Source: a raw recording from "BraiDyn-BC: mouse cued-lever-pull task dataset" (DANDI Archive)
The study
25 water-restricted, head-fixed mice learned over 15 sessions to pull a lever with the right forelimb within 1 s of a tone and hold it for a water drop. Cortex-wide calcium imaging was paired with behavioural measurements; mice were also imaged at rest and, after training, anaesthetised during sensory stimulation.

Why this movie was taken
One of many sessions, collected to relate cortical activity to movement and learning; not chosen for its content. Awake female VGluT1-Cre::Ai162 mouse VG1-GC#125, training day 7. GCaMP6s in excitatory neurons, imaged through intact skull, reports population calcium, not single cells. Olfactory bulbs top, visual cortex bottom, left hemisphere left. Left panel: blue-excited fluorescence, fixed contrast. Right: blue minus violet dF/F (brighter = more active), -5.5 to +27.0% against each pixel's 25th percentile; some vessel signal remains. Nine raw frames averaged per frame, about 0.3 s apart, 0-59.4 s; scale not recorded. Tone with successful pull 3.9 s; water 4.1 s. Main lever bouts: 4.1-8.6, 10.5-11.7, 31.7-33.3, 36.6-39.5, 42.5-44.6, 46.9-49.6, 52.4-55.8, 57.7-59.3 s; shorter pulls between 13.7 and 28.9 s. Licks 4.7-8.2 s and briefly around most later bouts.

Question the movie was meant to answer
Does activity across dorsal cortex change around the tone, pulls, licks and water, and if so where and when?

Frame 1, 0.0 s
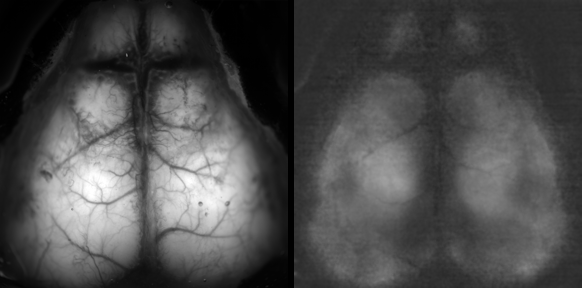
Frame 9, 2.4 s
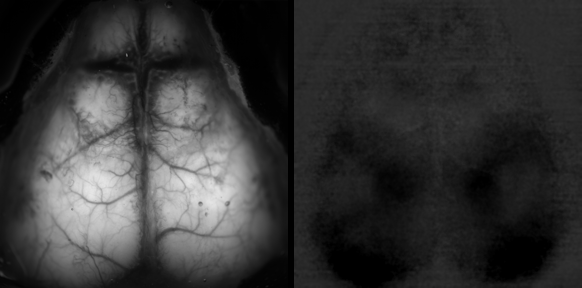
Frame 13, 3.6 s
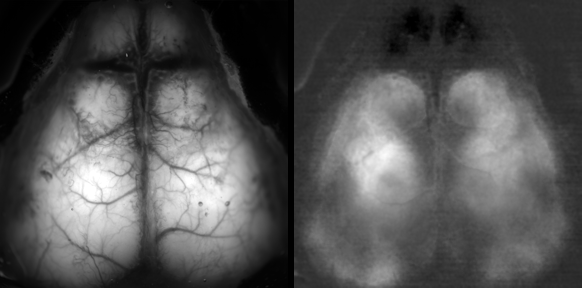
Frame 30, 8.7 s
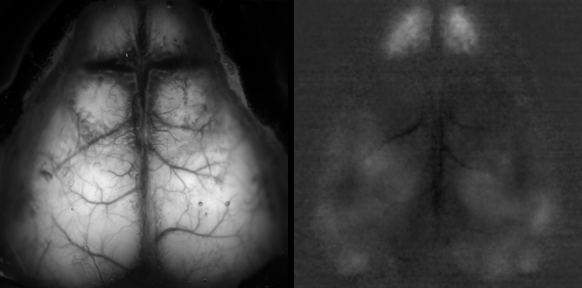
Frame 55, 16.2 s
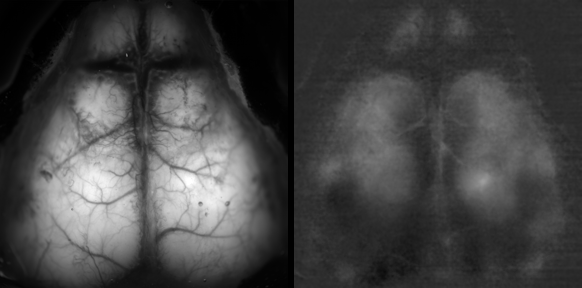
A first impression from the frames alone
The rewarded pull was probably already under way when the tone came. The left forelimb focus is already the strongest area in the 3.6 s frame, whose window ends at about the 3.9 s tone, and the listed pull starts at 4.1 s. GCaMP6s rises after spiking, so the firing began earlier still. The same forelimb pattern appears at 47.7 and 52.5 s in pulls with no tone listed. The trial scored as tone plus successful pull may therefore be a self-initiated pull that happened to meet the tone, or anticipation of it. If such trials are common on day 7, tone-aligned averages would mix cue responses with movement already in progress.

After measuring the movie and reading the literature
Cortex became active before the rewarded cue
In one rewarded trial (1 of 1 in this clip), the mouse's movement-related brain areas became active about 0.9 seconds before the tone, just after a stray lick contact, so the action may already have been starting, although no paw movement was measured.

The decisive tests, the lever trace below 1 mm and the paw video, could not be run. What follows shows when the cortex was active, not what the paw did.

A thirsty mouse must pull a lever within a second of a tone. In the one rewarded trial of this clip (1 of 1), its cortex was active before the tone. Both frontal areas and the lateral orofacial cortex rose in the frame spanning 3.0-3.3 s, then the limb areas; by 3.6-3.9 s the left forelimb cortex, opposite the lever paw, was strongest. The tone came at 3.9 s and the lever crossed threshold at about 4.1 s. The blue channel agrees and image movement is negligible. Averaging cannot place post-tone signal in the first two of these frames.

The first reader likened this to uncued pulls. The pattern is alike but the timing is not: in 11 of 12 tested uncued bouts it best matched 0.4-1.0 s after lever onset, here half a second before. Left dominance appeared in only 6 of 14 uncued bouts, so it is not a fixed signature.

Within this clip, frontal onset lies within 0.2 s of the first lick or pull in 12 of 14 uncued bouts (9-12 depending on threshold), and in the rewarded trial within 0.1 s of a lone lick contact at 2.9 s. The simplest reading is that a lick-and-forelimb bout began about 0.9 s before the tone. The task would not notice, because only travel beyond 1 mm counts and postpones the tone. Nor is coincidence surprising: 23% of moments follow a bout onset by a second or less.

Several results weaken this. In other movies only 13 of 25 uncued bouts show that alignment, and in 6 of 12 rewarded trials frontal cortex rose at least 0.4 s before the tone with no lick or pull listed. Quiet anticipation, or unrecorded movement, is therefore a serious rival, the more so as tones come 3-4 s after the last pull. A groom or reach followed by a true reaction is also possible. A clock error is unlikely.

The strong form was not seen in 12 other rewarded trials (largest left forelimb rise 8.8%, against 26.4%); weak rises were seen in 6 of 12 and before 1 of 2 missed tones. The reaction time trend is not significant. That such trials are common on day 7 is not shown.

The source paper notes premature pulls and forepaws moving before lever onset. Cortical change before self-timed pulls is known. This is one example of a familiar hazard in cued tasks.

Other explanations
1. Anticipation of the tone without movement (about 25%). For: tones come 3-4 s after the last pull, here at 3.9 s after a pull at 0.0 s; frontal onset preceded the tone in 6 of 12 other rewarded trials without a listed lick or pull. Against: the lick contact at 2.9 s, and the size of the left forelimb signal (0 of 12 others). Similar early frontal onsets also precede some uncued bouts (-0.9, -1.1 s), so they are not specific to tones.
2. A separate lick, groom or reach at 2.9-3.9 s, then a genuine reaction to the tone (about 25%, overlapping the best explanation). The lick sensor is electrical and a paw might trigger it. No second forelimb onset follows the tone, but GCaMP6s is slow and may hide one.
3. Timing error (under 5%): a constant shift would move all bouts; 12 of 14 uncued bouts align. In the anaesthetised session of the same mouse, responses to 5 of 5 flashes and whisker stimuli first appear in the frame beginning 0.2-0.3 s after onset. This session's own clock was not tested independently; 2 of 2 sounds gave no usable check.
4. Haemodynamic, motion or display artefact (under 3%).
5. Tone-evoked response: excluded for frames 11-12 unless rival 3 holds.
Chance: 23% of moments in the clip have a bout onset in the preceding 1 s, so a self-started bout meeting the tone needs no special cause.

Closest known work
Nearest: PMC9671502 Mitelut 2022 (opened): wide-field imaging in mice pulling a lever without cues; cortex changes seconds before pulls; 4 of 6 mice learned a 3 s lockout. Same: timed self-started pulls with preceding cortical change. Differs: no tone. Left as new: only this single example in a cued trial.
PMC12307678 (opened): same data; premature pulls and forepaw motion before lever onset acknowledged; pre-tone cortex not analysed in the passages read.
PMC8186564 Orsolic 2021 (opened): early licks follow expected change times; widespread action signals. Differs: visual task, licking.
PMC12005370 Zheng 2025 (opened): anticipatory lever releases in rats. Differs: lesions and spikes.
PMC13738511 and PMC13746218 (opened, only about 2,000 characters available): resting rotational phase at cue arrival predicts whether a mouse pulls. Same: pre-cue state matters in a cued lever pull; whether it uses this dataset could not be confirmed.

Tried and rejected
- Motion, repeated frames, correction artefact: none found.
- Constant timing error: rejected by uncued bouts and sensory responses.
- 'Common on day 7' in its strong form: not supported, 0 of 12 other rewarded trials; most are other mice or days, and only one clip of this session was seen.
- Pre-tone rise specific to success: rejected, 1 of 2 missed tones shows it.
- First-lick-or-pull alignment as a general rule: does not carry to other movies, 13 of 25.
- Left forelimb dominance as a mark of every pull: rejected, 6 of 14.
- Reaction time link: not significant.
- A similar early start on day 10 in the same mouse (lever 42.0 s, lick 41.3 s) is one case without a tone.
- Automatic peak search chose a frontal-lateral point in mouse 125, so a fixed forelimb ROI was used.

